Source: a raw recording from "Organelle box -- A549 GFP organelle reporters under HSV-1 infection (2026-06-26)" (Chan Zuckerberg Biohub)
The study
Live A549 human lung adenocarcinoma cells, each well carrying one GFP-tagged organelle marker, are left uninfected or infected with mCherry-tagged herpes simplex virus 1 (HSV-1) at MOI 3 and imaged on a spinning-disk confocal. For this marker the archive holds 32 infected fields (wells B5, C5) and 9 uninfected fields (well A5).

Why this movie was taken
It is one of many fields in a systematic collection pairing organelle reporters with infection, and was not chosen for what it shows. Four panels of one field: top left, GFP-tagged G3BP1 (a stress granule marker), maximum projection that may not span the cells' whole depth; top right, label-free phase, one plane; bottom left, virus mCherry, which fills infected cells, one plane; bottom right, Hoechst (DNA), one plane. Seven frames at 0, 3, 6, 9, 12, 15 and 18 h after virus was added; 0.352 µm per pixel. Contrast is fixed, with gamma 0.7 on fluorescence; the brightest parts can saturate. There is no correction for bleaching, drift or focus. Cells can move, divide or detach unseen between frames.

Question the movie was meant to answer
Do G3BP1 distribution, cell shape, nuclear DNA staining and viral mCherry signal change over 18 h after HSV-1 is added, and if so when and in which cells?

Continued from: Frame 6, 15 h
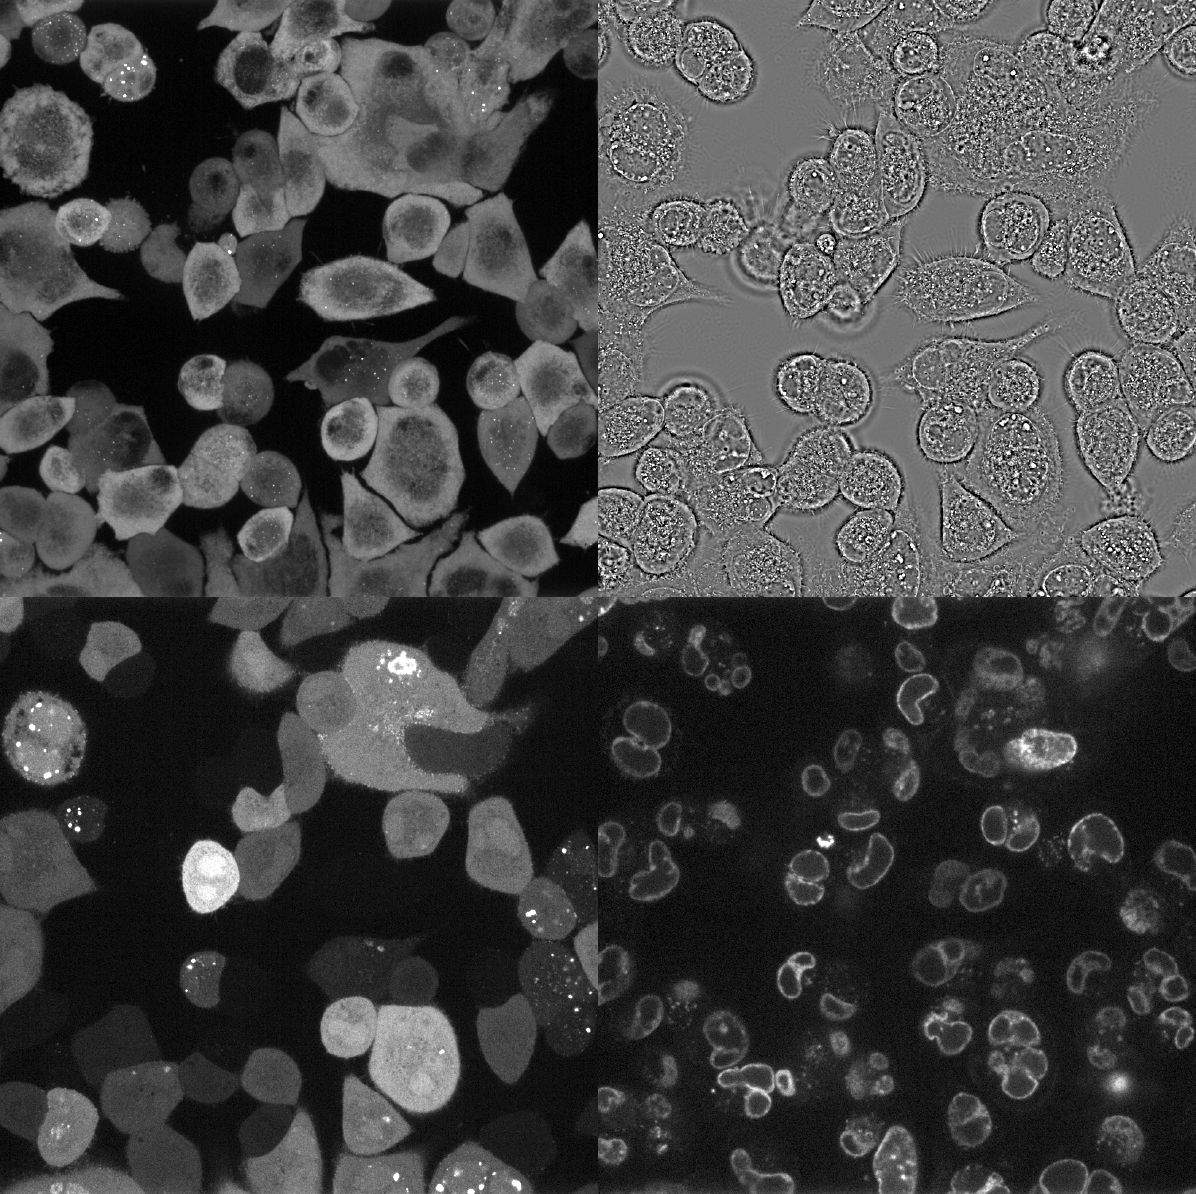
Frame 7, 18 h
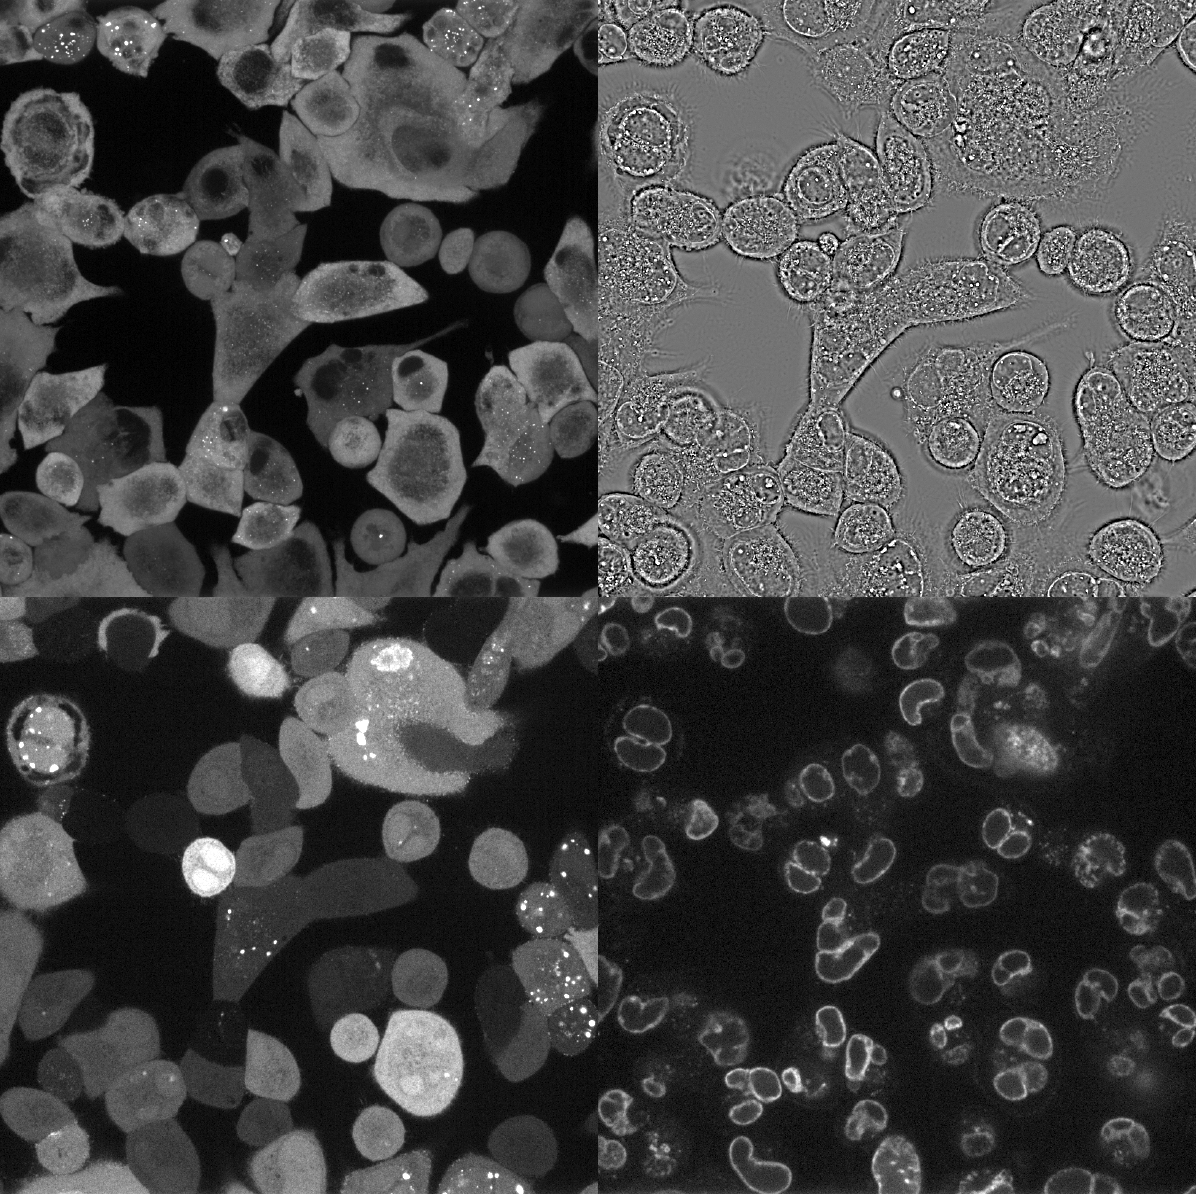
Late infection now involves nearly every cell, and several strongly expressing cells are changing physically. Three angular or oval cells with clear mCherry have become smooth spheres, probably through loss of adhesion, and their G3BP1 has evened out and, in the two clearest, dimmed by about 30%. Rounding should brighten a projection, and a large mCherry-bright neighbour loses only about 6%, so bleaching or shape alone is unlikely; viral host shutoff, degradation or leakage are possibilities.

G3BP1 remains spread over most nuclei, whereas cells in uninfected fields still exclude it at 18 h. A few flat cells with faint mCherry keep dark nuclei, so the change is not universal.

Puncta persist mainly where mCherry is faint or undetectable, including several rounded cells, so the inverse trend survives with exceptions. It still cannot separate viral suppression of granules from stress that limits the virus.

Cells are also interacting closely. One mCherry-positive cell now curves around a mCherry-poor, punctate neighbour, suggesting wrapping or early engulfment. A binucleate cell has a gap between its core and outer shell, from vacuolation, retraction or a cell-in-cell arrangement. A newly spread cell shares nearly even mCherry with the adjacent spindle cell, which had almost none at 15 h, but a G3BP1 boundary remains, so fusion is unproven. Hollow, rim-stained nuclei remain widespread, consistent with sustained chromatin displacement.

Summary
G3BP1 reports on translation: it stays dispersed in the cytosol until stalled initiation releases mRNA, then can condense with it into stress granules. Here it was smooth and excluded from nuclei at 0 h, in a nearly confluent sheet. Cells began compacting by 3 h, before any viral mCherry was visible. Faint mCherry appeared in a few cells at 6 h, in a dozen or more at 9 h, and in nearly every cell by 18 h, so viral expression was strongly asynchronous. Hoechst shifted from filled nuclei to thin rims, first in scattered cells at 6 h and widely by 15 h, probably because viral replication compartments displaced host chromatin. The broadest G3BP1 change was loss of nuclear exclusion: its signal over nuclei rose from about 0.17 of the nearby cytoplasm at 0 h to 0.63 at 6 h and 0.82 at 15 to 18 h. G3BP1 puncta formed only in a minority of cells from 6 h, then appeared, faded or persisted cell by cell. Retraction opened gaps, although some cells later spread again. The virus therefore probably remodelled nuclei and G3BP1 placement broadly, while granule assembly stayed limited.

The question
Largely answered. All four features change. Viral mCherry (6 to 18 h), rim-like Hoechst (clear at 9 h, widespread at 15 and 18 h) and loss of G3BP1 nuclear exclusion (from 3 to 6 h) are the clearest. Two uninfected fields imaged alike show none of these, stay spread and keep dividing; two further infected fields repeat them. Imaging stress is therefore an unlikely cause, although the uninfected well started sparser and inoculum effects remain possible. Typical G3BP1 brightness in cells also falls by about a third here and hardly at all in the uninfected fields, so bleaching does not explain it. Cell shape changes from 3 h, often before mCherry, which lags infection. Puncta occur mostly in cells with faint or undetectable mCherry (6, 9 and 18 h), while the brightest mCherry cells usually stay smooth; exceptions at 12 and 15 h rule out a strict inverse rule. The 3 h intervals hide event order. Puncta identity and viral suppression are untested.

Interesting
1. G3BP1 probably enters infected nuclei. Early on the signal rises mainly in compact cells, where cytoplasm overlies the nucleus, but a cell that stayed flat lost its nuclear hole between 9 and 12 h as its Hoechst became a rim and before strong mCherry. In other work G3BP1 colocalises with ICP0 and ICP4 in HSV-1-infected nuclei, and a related alphaherpesvirus protein draws it there and blocks granules (PMC11998503). Confidence is moderate because G3BP1 is a projection; single-plane imaging or fractionation would test it.

2. Cells may fuse or enclose one another. The large multinucleate region keeps sharply bounded mCherry-poor cells at 9 and 15 h, and a crescent-shaped mCherry-positive cell surrounds a punctate neighbour at 18 h. Enclosure is moderately likely, but fusion is uncertain because division failures predate infection. Membrane labelling, z-stacks and mixing of differently coloured cells would test both.

3. Viral mCherry takes different forms. Some cells at 15 and 18 h combine weak diffuse mCherry with many bright foci, others are bright and nearly even. Many foci lie within or along Hoechst rims, favouring nuclear replication or assembly sites; others are cytoplasmic and could be assembly or degradative compartments. Co-staining for capsid, Golgi and lysosomes would help.

4. G3BP1 dims by about 30% in cells that become spheres between 15 and 18 h, although rounding should brighten a projection. Shutoff, degradation or leakage could explain this. Volume-integrated G3BP1, a permeability dye and comparison with protein synthesis would separate them.

